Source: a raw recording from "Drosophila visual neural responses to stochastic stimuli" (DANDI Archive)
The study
The authors image neurons of the motion-detection circuit in the optic lobe of living fruit flies during visual stimulation. They alter ion channel expression in single cell types to ask how the timing of excitatory and inhibitory inputs relates to the speed tuning of motion detection. Mi1 cells are excitatory medulla inputs to the direction-selective T4 cells.

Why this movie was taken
It is one of many recordings, collected to measure Mi1 responses in control and manipulated flies; this female is a control with no manipulation listed (Mi1_GC6f). Mi1 neurons express GCaMP6f, which brightens as calcium rises. One two-photon fluorescence panel (930 nm), scale not recorded. The clip covers raw frames 1-780 of 11577, 4 averaged per frame (195 frames, about 0.31 s apart, 0 to 59.69 s). Times assume 13 Hz; the series header says 3 Hz, taken to be an error. Averaging hides fast changes. What was shown during the clip, and when, is not stored. Stripes or uniform background flicker are probably stray stimulus light. Frames appear already motion-corrected; 8 strongly shifted raw frames were moved back, so black margins and jumps may occur. Smoothing 1 px, fixed contrast, gamma 0.9, enlarged 2x; possibly rotated or mirrored. Nobody chose the clip for its content, so it may be uneventful.

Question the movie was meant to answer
How does calcium in Mi1 neurons of a control fly vary over time and across the field during a visual-stimulus session?

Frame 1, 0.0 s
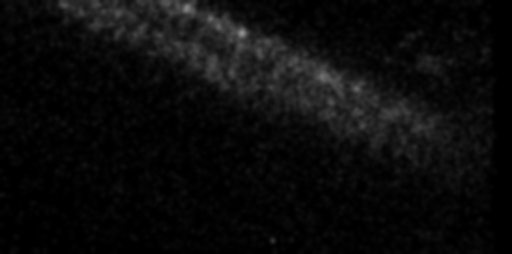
Mi1 neurons are the ON-pathway relay of the fly medulla, with one cell in each retinotopic column. The strip of GCaMP6f signal is probably a single layer of their arbors cut across many columns, so neighbouring stretches should view neighbouring points in space. Which layer it is (M1, M5 or the terminals in M9/10) cannot be told from this frame.

From other work, photoreceptors inhibit L1 when light increases, and L1 then releases less glutamate. This relieves inhibition through the chloride channel GluClα, so Mi1 depolarises, calcium enters and acetylcholine is released onto T4 dendrites. The inversion is not a single synapse: Mi1 keeps its ON response when GluClα is removed from Mi1 alone, and the GABA receptor Rdl also contributes (PMC6845231). T4 combines this excitation with inputs of different timing to compute direction, so the time course of Mi1 responses matters for speed tuning. This control fly gives the unmanipulated reference.

At the start, the Mi1 signal is dim, grainy and fairly even along the layer, with a few brighter spots, mostly along one edge, and a faint separate patch beyond that edge. The spots could be varicosities with more indicator or slightly higher calcium, or partly photon noise. No group of columns clearly stands out as active, but without a reference in time or a stimulus record, rest cannot be told from weak, uniform drive.

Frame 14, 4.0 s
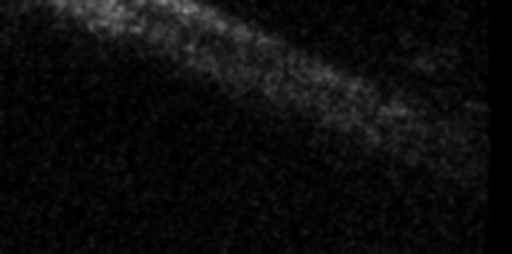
Mi1 calcium declines along the whole layer and then stays low. The signal falls from 0.3 s, losing about 40% in every group of columns by about 1.5 s, and is nearly flat to 3.7 s. The first frame was therefore not the floor. The tissue-free background stays constant during this fall, so no change in stray stimulus light accompanies it. Since the clip starts at the beginning of the recording, the cells may be settling after the scan came on or after an earlier stimulus, with calcium being cleared as drive ends; the tissue also shifts, and a small focus change could contribute.

At 4.0 s the background more than doubles across the whole field, which means that stimulus light comes on part-way through this frame. Mi1 has hardly answered yet: once the added light is discounted, the middle and far arbors sit only slightly above their low level, while those toward the end of the strip that leaves the field at the top have begun to brighten.

A light increase is the natural drive for these ON cells, because L1 then releases less glutamate and frees Mi1 from inhibition, so a calcium rise would be expected to follow.

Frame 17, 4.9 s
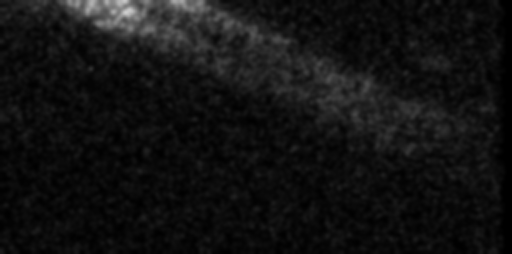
Mi1 cells respond to light coming on. The background, about four times its dark level by 4.3 s, stays high to 4.9 s over the whole field, so the stimulus is probably a wide-field light step. Middle and far columns peak together at 4.3 s, at about three times their resting signal in the middle, drop steeply by 4.6 s and are nearly back to rest by 4.9 s. The light is still on, so the cells stop responding to a steady stimulus.

Other work describes Mi1 as a band-pass cell whose response to a step peaks and decays (PMC7069908), and shows that GABAergic feedback from C2 sharpens its timing (PMC13211874). Such adaptation emphasises the moment of change, which T4 needs for motion timing. GCaMP6f unbinding and frame averaging smooth the true time course.

The top-end columns behave differently: they climb from 4.3 s, reach their maximum by 4.6-4.9 s and hold it. All columns begin together, so this is a slower, more sustained response and not a stripe arriving later. Those columns may look at a dimmer or partly lit region, but that is a guess.

The brightest points lie along one edge and some persist from 4.3 to 4.6 s, so they are probably varicosities.

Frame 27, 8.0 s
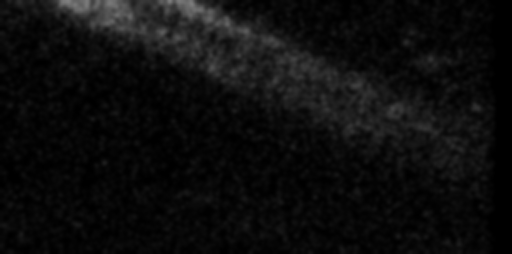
Mi1 columns at the top end show a sustained response to light and then a second rise when it goes off. Their signal holds to about 5.2 s and sags by 5.8 s, while the middle columns have already been at rest since about 5.2 s despite the light. The background falls to its dark level at about 6.1 s, after some 2 s of light. By 6.5 s the columns next to the top end nearly double, with distinct bright varicosities, the extreme top end rises by about a third, and the middle columns drift up slightly. The rise fades over about a second, to near its earlier level by 7.7-8.0 s.

A calcium rise at light-off is unexpected for ON cells: in other recordings Mi1 returns to baseline at the end of a full-field flash (PMC13211874). The fall in stray light cannot produce it, since it would lower the signal.

It could be a rebound as inhibition from neighbouring columns or feedback cells is released, especially if these columns' centres were weakly lit while their surroundings were bright. That is a guess; the graded pattern, strongest toward the top end, fits a difference in what the columns see. At 8.0 s the background begins to brighten again, as a second light step starts.

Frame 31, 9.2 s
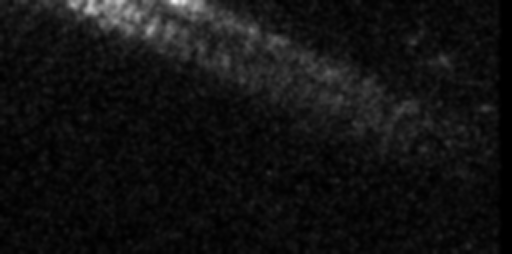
Mi1 cells answer a second wide-field light step, 4 s after the first, in the same way. The background is fully bright by 8.3 s and stays so to 9.2 s. Middle and far columns peak together at 8.3 s, at about three times rest, have lost roughly 60% of the rise by 8.6 s and are close to rest by 8.9-9.2 s with the light still on. The repeat shows that the decay is a property of the response, an adaptation to steady light, and does not need the light to move away.

The top-end arbors climb steadily from 8.3 s and are at their plateau by 9.2 s. They begin with the others but rise more slowly and do not fall, so the later peak reflects a different time course and not an edge arriving later. These columns may receive weaker light, or less of the feedback that cuts the response short; nothing here separates these possibilities.

The varicosities along one edge again stand out most, probably where calcium entry or indicator is concentrated. Stray light adds a uniform amount to the whole field, far less than the rise in the middle columns.

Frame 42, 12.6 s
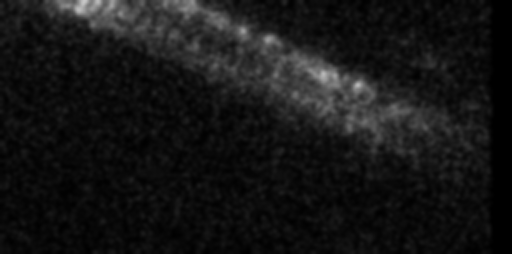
Mi1 cells go through light-off and then a third light-on response. The top-end columns hold their raised signal to about 10.2 s, when the background drops and the light goes off after 2 s. At 10.5 s the columns beside the top end rise by about half, the extreme top end only slightly, and brightness extends somewhat further along the layer. This wanes by 11.1-11.7 s. The same event followed the first light-off at 6.1 s, so it belongs to the stimulus cycle, as a rebound or release from inhibition.

The light comes on again just after 12.0 s. Middle and far columns, low until then, peak at 12.3 s at over four times rest, especially in varicosities along one edge, and have already lost about half of the rise by 12.6 s while the light stays on. Three onsets 4.0 s apart, each with a step in the background, identify a regular 2 s on, 2 s off wide-field light as the drive, not spontaneous activity.

The top-end columns rise modestly and are still climbing at 12.6 s. The tissue shifts toward 12 s and the separate patch fades in the shifted frames, so focus may alter the exact peak heights.

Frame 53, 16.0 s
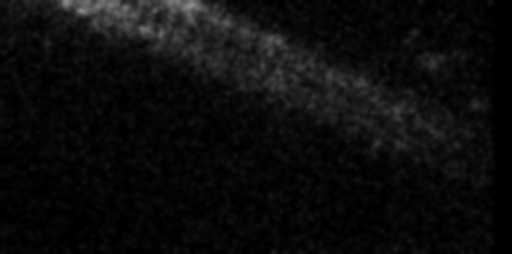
Mi1 cells in the middle and far columns adapt to the third light step within a second: calcium is about half-way down at 12.6 s and at rest by 13.2-13.5 s, varicosities included, although the light stays on until about 14.1 s. The speed argues against slow focus drift, and the unchanged light against a stimulus that moved away. Other work attributes part of such shaping to GABAergic feedback from C2 onto Mi1 (PMC13211874).

The top-end columns rise only modestly, are highest at 12.6 s and sink slowly through 13.8 s, again slower than the rest.

When the light goes off, the columns beside the top end brighten by about two thirds at 14.5 s, and the extreme top end follows to 14.8 s, with the signal reaching further along the layer and staying partly raised to 15.4 s. This third light-off response, about 2 s after the light-on response, confirms that both phases belong to the 4 s cycle.

At 16.0 s the background has started to rise and the fourth light step is beginning, but the middle columns are still at their low level, so a calcium response has yet to develop.

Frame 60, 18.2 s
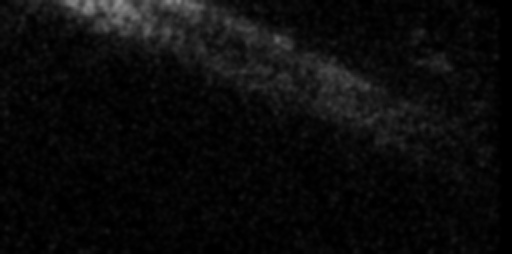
Mi1 cells give a fourth response to the repeating light step. Middle and far columns are low at 16.0 s, peak within one frame at 16.3 s at over four times rest, have lost more than half of the rise by 16.6 s and are at rest by 17.2 s, while the background shows the light still on until about 18.1 s. Onsets at 4.3, 8.3, 12.3 and 16.3 s give a period of 4.0 s, and the response shows no sign of fatigue.

The top-end columns start in the same frame as the others but continue to climb and are brightest at 16.6 s, about one frame later, then decline over more than a second. With a light step that reaches the whole field at once, this lag is a slower response and not an edge crossing the retinotopic map. Why these columns differ is unknown; weaker illumination of their receptive fields or different inhibition would both serve.

The same edge varicosities shine at 16.3 and 16.6 s, and one stays faintly visible at 18.2 s, so they are probably fixed sites of concentrated indicator or calcium entry. By 18.2 s the background is falling, as the light goes off.

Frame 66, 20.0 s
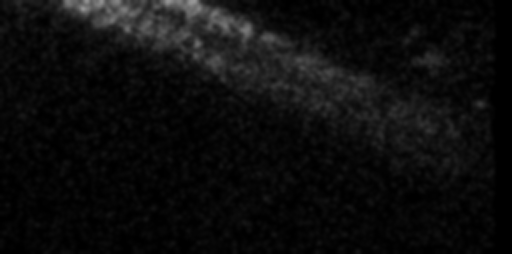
Mi1 cells show their fourth rise at light-off. The background is at its dark level by 18.5 s, and the columns beside the top end brighten by about a third in the same frame. A weaker rise reaches some middle columns by 18.8-19.4 s, and the farthest columns gain about half or more by 19.4 s. Light-off rises came at 6.5, 10.5 and 14.5 s too, so this phase is locked to the end of the 2 s light.

This phase is graded and drawn out, lasting over a second, unlike the sharp light-on response of the middle columns. It is also smaller than the first three times. By 20.0 s most columns are fading again.

The fall in stray light cannot cause a rise. Other work gives Mi1 a fast ON and a slow OFF component in its filter (PMC13211874), which makes it suppressed some time after light and could produce a rebound when that suppression ends; release from inhibition by lit neighbours is another possibility. Both are guesses. The tissue shifts slightly, so focus may modify the pattern. At 20.0 s the background begins to rise, and the fifth light step starts with no middle-column response yet.

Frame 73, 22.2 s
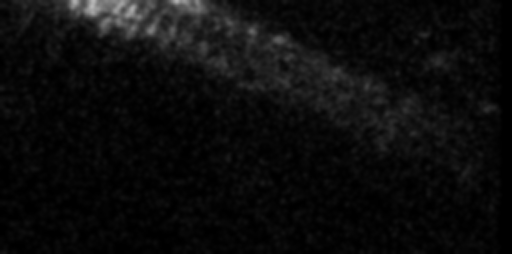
Mi1 cells in the middle and far columns give their fifth response to the repeating light. Calcium is low at 20.0 s and jumps within one frame at 20.3 s to about four times rest, most strongly in the varicosities along one edge but also through the depth of the layer. It has lost over half of the rise by 20.6 s and is near its low level by 20.9-21.2 s, while the light stays on until about 22.1 s. The cells thus signal the increase and then adapt, cycle after cycle, without obvious fatigue.

The top-end columns rise at 20.3 s with the rest, are brightest at 20.6-20.9 s and then sink slowly, remaining above their starting level to 22.2 s. The lag of one to two frames recurs while the background steps up everywhere at once, so it reflects slower, longer-lasting drive or weaker adaptation in these columns and not a stripe crossing them.

The stray light adds a small uniform amount that cannot explain the local peak. At 22.2 s the background is falling as the light goes off; no light-off rise is visible yet.

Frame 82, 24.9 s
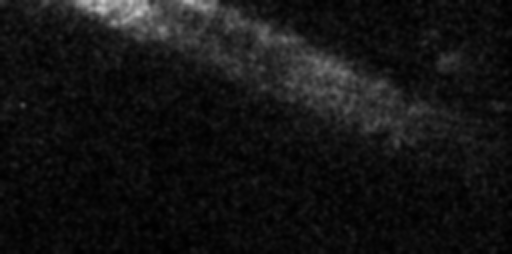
Mi1 cells pass through a weak light-off phase and a sixth light-on response. After the light goes off at about 22.1 s, the columns beside the top end rise only slightly at 22.5 s, much less than after the earlier flashes, so this phase is real but variable. A few middle-column varicosities brighten at 23.1 s and mostly fade by 23.4 s with the light off, but the tissue shifts then, so a focus change could explain them.

The light comes on again after 24.0 s. Middle and far columns peak at 24.3 s at over four times rest, through the depth of the layer, are clearly lower by 24.6 s and have lost most of the rise by 24.9 s while the background remains bright. The interval since 20.3 s is 4.0 s, as before, and the response is as strong as any so far.

The top-end arbors wane until 24.0 s, then brighten from 24.3 s to a plateau by 24.6-24.9 s and hold while the middle columns fall. They start with the others, so once more the difference is in duration: these columns follow the steady light, whereas the middle ones mark its onset.

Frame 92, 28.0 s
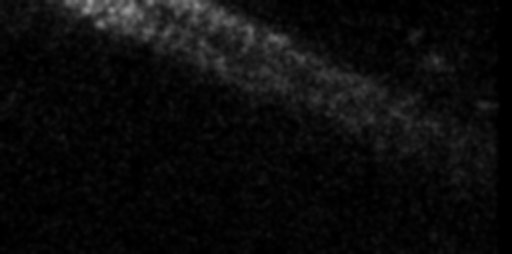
Mi1 cells finish their sixth light-on response and pass through another light-off rise. In the middle and far columns, calcium keeps falling from 24.9 s and is low by 25.8 s, with the light still on until about 26.1 s, so the cells adapt once more. A few edge varicosities nearer the top end are brightest at 25.5 s and dimmer by 25.8 s; the tissue shifts then and the texture sharpens, and no light change accompanies them, so a focus change is the likelier cause. The top end stays on its plateau throughout.

At 26.5 s, as soon as the light is off, the columns beside the top end rise by about a third, the extreme top end somewhat less, and the farthest columns briefly double their small signal; the middle of the layer hardly changes. The light-off phase was nearly missing after the fifth flash, so it varies from cycle to cycle, and it is strongest toward the two ends of the visible layer. It declines gradually through 27.1-28.0 s, leaving the top end highest.

At 28.0 s the background has begun to rise with the seventh light step, but no middle-column response has developed yet.

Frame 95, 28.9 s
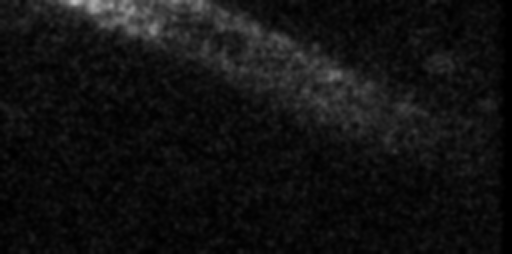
Mi1 cells in the middle and far columns give their seventh response to the light step. The arbors are low at 28.0 s, reach about four times rest at 28.3 s, have lost some 40% of the rise at 28.6 s and are close to rest at 28.9 s. The background meanwhile steps up and stays up, so the light is still on while the cells fall silent. Six cycles since 4.3 s average 4.0 s, the regularity of a timed stimulus.

The rise takes at most one frame and the fall about two. GCaMP6f itself decays over a few tenths of a second, so the depolarisation may be shorter than the signal. This peak is somewhat lower than the previous four, a first hint of weaker drive or adaptation, though tissue shifts can change it by as much. Calcium rises in edge varicosities and in short strands running across the layer, probably neurites of single columns.

The top-end arbors respond little this time, gaining only about a tenth by 28.6 s. Their slower, sustained response thus varies between flashes far more than the sharp one, which argues against a fixed spatial sequence.

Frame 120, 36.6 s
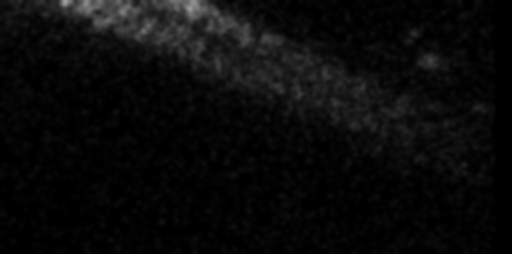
Mi1 cells lose the 4 s rhythm because the light steps stop. The seventh flash ends at about 30.1 s with the middle columns already at rest, and the light-off rise is the largest of the series: by 30.8 s the columns beside the top end double, the middle columns nearest them also gain most of their resting signal again, and the extreme top end rises by about a quarter to a third. Calcium stays up to about 31.4-31.7 s and sinks to its resting level by 33.5-34 s.

After this the background remains at its dark level. No step occurs near 32.2 or 36.2 s, and no middle-column response appears there, so the silence reflects a missing stimulus and not fatigue. A patch of middle columns brightens briefly near 32.0-32.3 s to less than twice rest; the tissue shifts slightly then, so this may be weak activity or focus.

From about 34 to 36.6 s the layer is quiet, with the top end brighter than the rest but no longer responding. The separate patch has slowly become brighter and sharper since the start, so a slow focus drift probably accounts for part of the top end's lasting excess.

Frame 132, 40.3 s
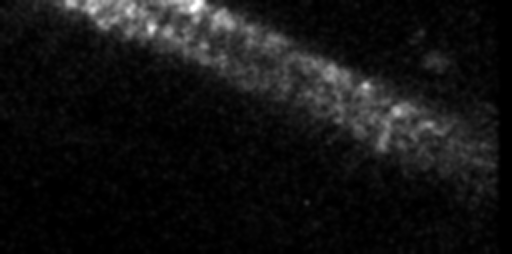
Mi1 cells become active again, without the wide-field light steps seen earlier. Calcium rises mildly along much of the layer from 37.5 s, by about a quarter to a third in the top-end and middle columns, and holds to about 39 s. The background stays dark, so the visual change, if there is one, is dimmer or smaller than the flashes.

From 39.4 to 39.7 s the middle and far columns step up by about 70%, while the top end does not change. The farthest columns are still near rest then, but they brighten at 40.0 s and by 40.3 s have tripled, overtaking the others in relative strength. A strand crossing the layer, probably a single column's neurite, and far-column edge varicosities stand out.

The rise is now steepest at the far end of the visible layer, so light is probably reaching the receptive fields of those columns, as a bright bar or edge entering from that side would do. The small earlier step in the middle columns may be weak, broad drive; two steps of different strength do not establish a direction.

The separate patch does not jump, which argues against stray light or gain; tissue movement may still affect sharpness.

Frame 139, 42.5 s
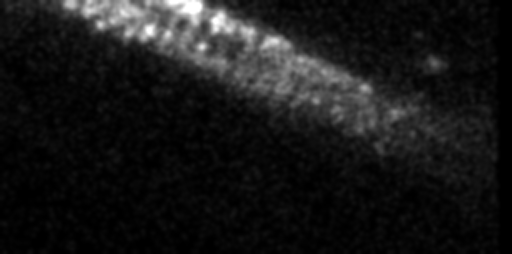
Mi1 cells respond in sequence along the layer, from the far columns toward the top end. The farthest columns peak at 40.6 s, with the strand crossing the layer, the neighbouring far and middle ones at 40.9-41.2 s through the layer's depth, the next at 41.2-41.5 s and those nearer the top end at about 41.8 s. Columns switch off in the same order: half-decay comes near 41.3 s at the far end and near 42.5 s in the middle. Peaks reach eight to nine times rest above baseline, about twice the flash responses, and the brightest spots are clipped, so the true peaks are higher.

This ordered advance, with a sharp leading limit at 40.9 s, is the clearest support so far for a bright bar crossing the retinotopic map, each column depolarising as light reaches it and falling as it leaves; a sequence of local flashes could look similar. A bar may drive Mi1 harder than a wide-field flash because less of the inhibitory surround is lit, but this is a guess.

The top end rises only gradually, by about a quarter, with bright edge varicosities. The slight glow beside the active columns follows them and is probably scattered fluorescence; the far background hardly changes.

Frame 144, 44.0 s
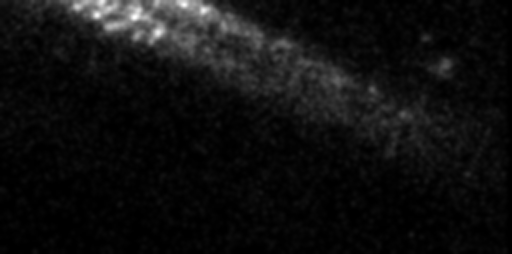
Mi1 activity completes its passage along the layer: it fades in the middle and far columns and reaches its latest, weaker maximum at the top end. The middle arbors dim in small steps from 42.5 s and are close to rest by 44.0 s. Columns nearer the top end peak later, at about 42.2-42.8 s, and the top end itself at about 42.8-43.1 s before declining, with varicosities along the edge opposite the usual one standing out. The bright stretch therefore advances as well as shrinking, which extends the sweep and supports a bar moving away from the far columns.

The top-end rise is small, roughly a third above its level when the sweep began, and broad in time, like these columns' slow responses to the flashes. They may see the bar weakly or at an angle, but that is a guess.

The tail in the middle columns takes over a second, longer than GCaMP6f's own decay of a few tenths of a second and slower than after a flash. Excitatory drive probably wanes slowly here as the bar recedes, or calcium cleared after a large load takes longer. The tissue shifts at about 43 s, after these peaks, so focus may modify the last frames but did not produce the order.

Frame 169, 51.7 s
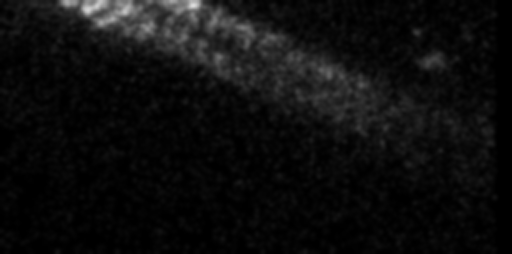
Mi1 cells settle into a low, nearly steady state with no sharp response in any group of columns. The top-end arbors lose their late brightness by 45-46 s, and the middle and far columns stay near rest. No frame shows a flash-like peak or a sweep, and the background stays dark, so the stimulus probably paused or gave these columns little change.

One weak event stands out: near 48.0-48.6 s most columns rise together, by about half in the middle and far ones and by a quarter to a third at the top end. The middle and far columns mostly return within about a second, while the top end stays higher. Its small size and lack of order suggest a weak, broad drive or spontaneous fluctuation; the tissue moves at about that time, so focus may contribute.

The top end remains brightest throughout, at more than twice its level in the first seconds, whereas far columns have kept their resting signal. The separate patch has also doubled slowly. A gradual focus drift that brings that end into view is the simplest reading, so its excess should not be taken as prolonged drive. The preserved baseline argues against severe bleaching.

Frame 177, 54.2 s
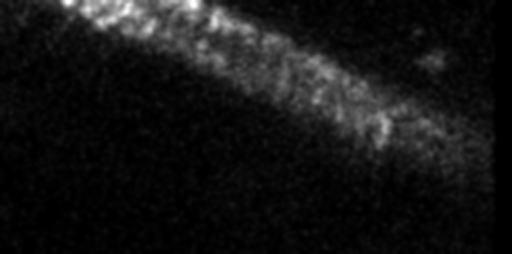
Mi1 cells fire in a second clear sweep, this time from the top-end side of the middle columns toward the far ones, opposite to the sweep at 40.6-41.8 s. Columns beside the top end are already rising at 52.0 s, by up to two thirds within one frame, and varicosities along the usual edge light up by 52.6 s. Middle columns peak at 52.9 s through the layer's depth, the next at 53.2 s and the farthest, with their strand crossing the layer, at 53.5-53.8 s as the middle fades. Columns also switch off in this order, and peaks again reach about eight times rest above baseline in the strongest group.

Both rise and fall travel together, so a bright bar moving the opposite way across the retinotopic map is now the best explanation. Other work treats the inputs to T4 as non-selective for direction (PMC6917495), so responding to both directions is expected; T4 extracts direction by comparing inputs.

The top end takes part weakly and slowly, rising by about a third from 51.7 s to a maximum near 53.5 s. The background far from the layer stays nearly dark, so stray light is not the cause.

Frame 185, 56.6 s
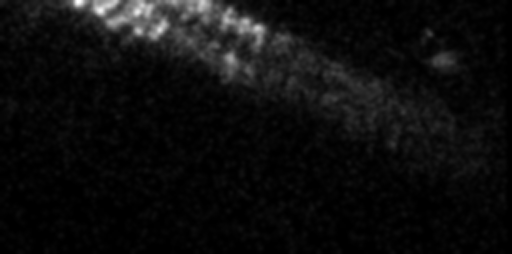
Mi1 cells in the middle and far columns switch off after the sweep. Calcium is still two to four times rest at 54.2 s, weaker at 54.5 s and near its low level by 55.1 s; the varicosities and the far strand crossing the layer fade too. Clearance within about 0.9 s is roughly twice as fast as the slow tail after 42.5 s from a similar level, so excitatory drive ends more promptly here, as expected once a bright bar has left these receptive fields. The small rise at 55.7 s is no larger than ordinary fluctuation.

The top-end columns relax more slowly, from about 115 to 90% of their level at 55.1 s between 54.2 and 55.7 s, and hold near that level to 56.6 s. At 56.6 s their varicosities look crisp along both edges, with a fairly sharp limit toward the dim middle columns, but their total signal is no higher than at 56.0 s. The tissue has shifted, so better focus, not a new calcium rise, probably sharpens these spots. No neighbouring columns follow.

The background stays dark and no new light response begins in this interval.

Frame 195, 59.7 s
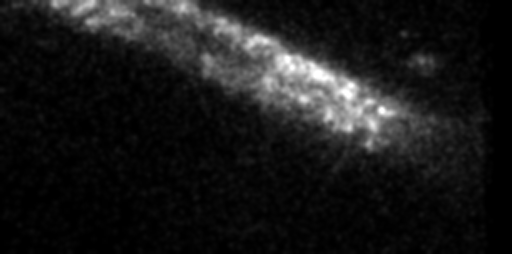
Mi1 cells in the middle and far columns end the clip with a strong new calcium response that begins at the far end. The layer is quiet from 56.9 s, when the top end drops to a lower level, to 59.1 s. At 59.4 s the far columns jump to several times rest, with the relative rise falling off steadily toward the top end; at 59.7 s the far columns are still high, the middle ones have climbed further and the front lies closer to the top end. The signal runs through the layer's depth and is most intense in varicosities along the usual edge.

The farthest columns take part as well: they rise about fivefold at 59.4 s, though they look dim because they hold little signal at rest. They have already stopped rising at 59.7 s while the middle columns still climb.

This is how the sweep at 40.6 s started, so a bright bar or edge is probably again entering from the far side and relieving the inhibition of Mi1 column by column. Two frames give a likely direction, and the rest of the passage and the shut-off lie beyond the clip.

The tissue shifts here, but the background shows no uniform step and the separate patch changes little. These cells remain excitable after a minute of imaging.

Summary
Mi1 cells relay light increases, one per medulla column, to T4. In other work, light relieves Mi1 from glutamatergic inhibition driven by L1, with GABA receptors contributing (PMC6845231); Mi1 depolarises, calcium enters and acetylcholine is released. GCaMP6f here reports the calcium step across a retinotopic strip of arbors.

Stray light in the background reveals the early stimulus: seven wide-field steps, about 2 s on and 2 s off, from 4 to 30 s. At each light-on (4.3 to 28.3 s, every 4.0 s) middle and far columns peak together at three to over four times rest and are near rest within about a second, with the light still on. Top-end columns start together with them but respond more slowly and stay raised, and columns beside them rise again at light-off. The rhythm ends because the light steps stop. Later, activity sweeps from the far columns toward the top end (40.6 to about 43 s), then the opposite way (52.0-53.8 s), and a third response begins at the far end at 59.4 s. Moving bright bars are the likely cause, but no record confirms this.

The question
The movie answers this partly. Mi1 calcium varies as brief responses to light onset that adapt during steady light, simultaneous along the layer during flashes and ordered during sweeps. The frames at 16.0-17.2 and 20.0-20.9 s show the flash response and its decay under continuing light; 40.6-41.8 and 52.6-53.8 s show opposite sweeps; 59.4-59.7 s shows a new front. Responses remain strong at the end, so neither fatigue nor bleaching dominates.

Without the stimulus record, the clip cannot give precise latency, receptive-field position or speed tuning. Averaging to 0.31 s hides the kinetics, tissue shifts and a slow focus drift affect the top end, and one control fly allows no comparison with manipulated flies.

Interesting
1. Columns beside the top end brighten at light-off (6.5, 10.5, 14.5, 18.5, 26.5 and 30.5 s, barely at 22.5 s), although published Mi1 flash responses return to baseline then (PMC13211874). Release from surround or feedback inhibition is possible. I am fairly sure of the pattern and unsure of the cause. Test with ON and OFF discs of increasing size, with logged timing.

2. Calcium falls at different speeds: to near rest in about 0.6-0.9 s after a flash, with the light still on, about 1.2 s from half-height to near rest after the second sweep, and over 2 s after the first. The flash decay is adaptation; after sweeps, drive may fade slowly or calcium may clear more slowly. I am fairly sure of the difference, less of the cause. Test with voltage and calcium imaging during bars of varied width and speed, with C2 feedback silenced.

3. Sweep responses are about twice as large as flash responses in the same columns. Less inhibitory surround may be lit by a bar, or the bar may be brighter. I am sure of the difference, not of the cause. Test with bars and flashes of matched brightness.

